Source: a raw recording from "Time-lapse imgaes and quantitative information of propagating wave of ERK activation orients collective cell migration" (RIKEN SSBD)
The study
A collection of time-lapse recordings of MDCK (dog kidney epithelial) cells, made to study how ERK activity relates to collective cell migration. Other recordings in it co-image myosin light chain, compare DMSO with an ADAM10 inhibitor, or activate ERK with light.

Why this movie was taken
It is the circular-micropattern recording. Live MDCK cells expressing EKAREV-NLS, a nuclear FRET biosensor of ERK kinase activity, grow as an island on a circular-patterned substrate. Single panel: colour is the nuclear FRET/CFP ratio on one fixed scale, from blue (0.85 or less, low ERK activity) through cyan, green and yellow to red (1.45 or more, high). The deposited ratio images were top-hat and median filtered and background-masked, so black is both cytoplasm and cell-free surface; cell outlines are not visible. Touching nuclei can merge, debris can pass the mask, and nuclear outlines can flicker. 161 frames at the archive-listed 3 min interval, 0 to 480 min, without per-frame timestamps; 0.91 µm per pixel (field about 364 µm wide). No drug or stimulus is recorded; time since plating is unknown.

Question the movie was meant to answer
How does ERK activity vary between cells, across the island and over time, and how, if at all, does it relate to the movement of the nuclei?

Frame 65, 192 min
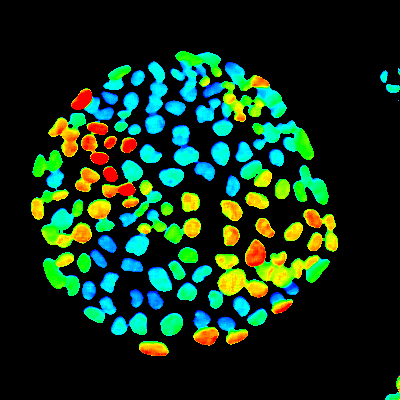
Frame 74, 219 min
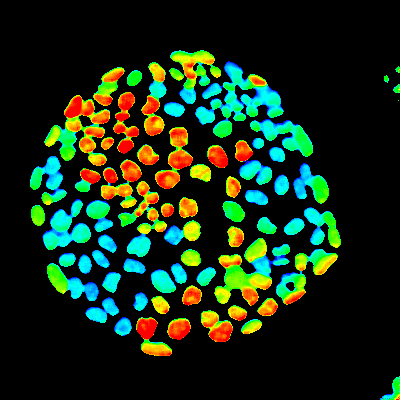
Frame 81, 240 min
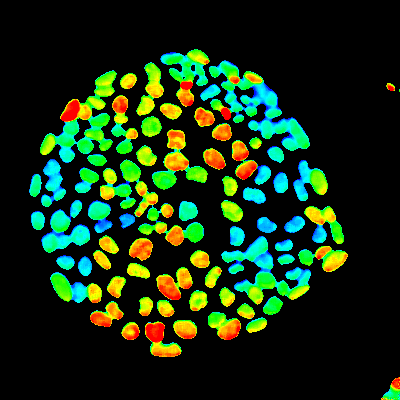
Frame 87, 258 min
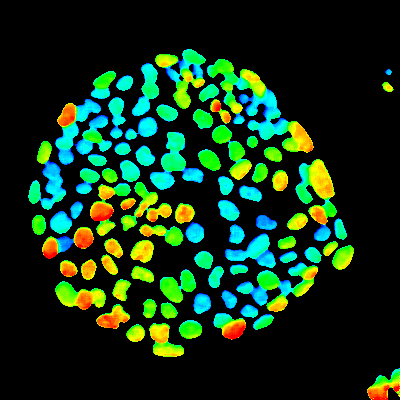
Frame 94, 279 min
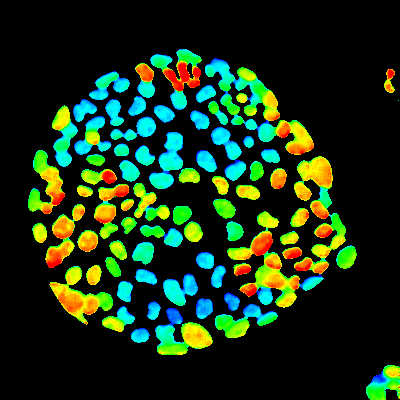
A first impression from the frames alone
Nuclei start moving toward the wave source shortly before their own ERK rises. Seen, from the tracking in the notes: after subtracting rotation at the same radius and time, movement toward the source is absent 10-25 min before firing, about 2 µm/h at 3-9 min before, and about 5 µm/h over the next 20 min. Known: stretch can activate ERK in MDCK cells, and ERK can drive contraction. Inference: the quiet cell may first be pulled by its active neighbour, so deformation would precede activation, and its own ERK-driven motility would then add to the movement. Sensor lag or errors in onset timing could produce the same small lead.

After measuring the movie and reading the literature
Slight drift toward ERK waves before switching on
In one disc of kidney cells, 100 of 149 measured ERK switch-ons were preceded by a very slight speeding-up of the nucleus toward the incoming wave, by less than a micrometre in all; quiet neighbours that did not switch on showed no detectably smaller drift, so nothing here shows that the drift triggers the switch.

What cannot be settled comes first. Whether a pull on a quiet cell triggers its ERK needs membrane strain at higher speed and blocked contraction or ligand shedding; none is in the movies available. The light-started movie, the one place where waves are imposed, shows no early movement.

What is seen: in this rotating MDCK disc, ERK rises sharply, and the mean ratio is flat until the last frame before onset. Against that clock, nuclei accelerate slightly toward the wave source over the preceding 10 min or so. This holds in 100 of 149 interior events, against half at shifted times, and in 19 of 23 space-time blocks. The mean change is 1.74 um/h [1.14,2.45], followed by 4-5 um/h after onset. Shuffled times and directions give nothing. The first reader's numbers are close to right.

The limits are considerable. The shift is about half a micrometre, under a pixel. Only 86 of 156 nuclei actually move toward the source before onset, and after affine background removal the mean absolute speed is zero, though the acceleration stays at 1.32 [0.64,1.98]. The deposited ratio was top-hat and median filtered and masked. Spatial filtering should not favour one axis, and an ERK step of one or two frames argues against heavy smoothing in time; but the unfiltered data were not available, and a nucleus is not a cell outline.

Cause: I infer mechanical coupling. Upstream gaps open before onset and close afterwards, but any wave in which cells move at their own onset would do this. Among quiet cells beside active ones, 75 of 113 about to fire and 52 of 80 that stayed quiet moved toward them; the difference is -0.03 um/h [-1.03,1.02]. So drift is not shown to predict firing, nor shown to be equal. Other measurements are awkward for simple tugging: the about-to-fire group loses its significance with affine background (62 of 113) and against the same cells at other times, there is no clean fall-off with distance, and cells without close active neighbours still drift.

Other movies: a strip shows a weak lead, 0.60 um/h [0.13,1.23]; light-started waves none, -0.59 [-1.53,0.41], although upstream gaps open there too. Sensor lag alone would be expected in both, but the preparations differ.

In print: the source paper could not be read. A review reports strain leading ERK by 3 min in MDCK sheets, and a cochlear study a 24 min lead. This is a new setting of a known sequence, seen in one disc and weakly in one strip.

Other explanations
1. Drift reports the stretch that triggers ERK (first reader): about 20%. For: in print for MDCK, strain leads ERK by 3 min (secondary source); gaps open before onset, also in FigureS4 (+2.8 [2.2,3.6]). Against: no predictive value and no detected soon-versus-stay difference in main, strip or FigureS4. In the strip, 39 of 60 about-to-fire cells move toward against 27 of 58 stay-quiet, difference 0.32 [-0.55,1.04]: leans this way, not significant. The deciding tests (membrane strain at 30 s or faster, contraction or shedding blocked) cannot be run here. This overlaps with the best explanation, which differs only in not requiring the trigger.
2. Sensor lag, movement really simultaneous with ERK: about 15%. For: no faster imaging; some minutes of delay plausible. Against: same sensor, no lead in FigureS4, but that preparation differs.
3. Onset error or velocity smoothing: under 3%; raw steps, flat ERK, failed jitter simulation.
4. Mask, filter or background artefact as the sole cause: under 5%; mask area up about 1.3% before onset and 7% after, shuffles flat. Background choice does change absolute speed.

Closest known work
Nearest: PMC10638131 (opened, review), reporting Hino et al. 2020: in migrating MDCK sheets strain rate along the migration axis precedes ERK activation rate by 3 min; ERK then drives contraction that stretches followers. Same: cell type, order, time scale. Differs: image-velocimetry strain in directed sheets, not single nuclei aligned to their own onset in a rotating closed disc; the passages read mention no comparison with non-firing neighbours. Hino 2020 itself was not available. Left as possibly new: only that comparison, which is inconclusive.
PMC7935486 (opened): mouse cochlear duct, extension rate leads ERK rate by 24 min; different tissue and method.
PMC7892579 (opened): model and wound data, cells migrate opposite to ERK waves; no lead in the passages read.
PMC8548211 (opened): states ERK waves are induced by stretch from leader cells; ligands needed.
PMC12395394 (opened): model of stretch-triggered contraction waves.
PMC12377714 (opened): ERK waves and mechanics in follower cells.

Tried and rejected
Onset jitter, shuffled times and directions, perpendicular component, four backgrounds, realignment to the last quiet frame, mask-area change: none removes the acceleration. Wave-speed split: slow waves seem to ramp slightly earlier than fast ones, too noisy to claim. Distance decay: not found. Firing versus non-firing neighbours: no detected difference in three movies, low power, especially FigureS4 (17 stay-quiet cells). My earlier wording that both groups move 'the same way' was too strong and is withdrawn. FigureS4 beads not analysed; no blocker movies available.

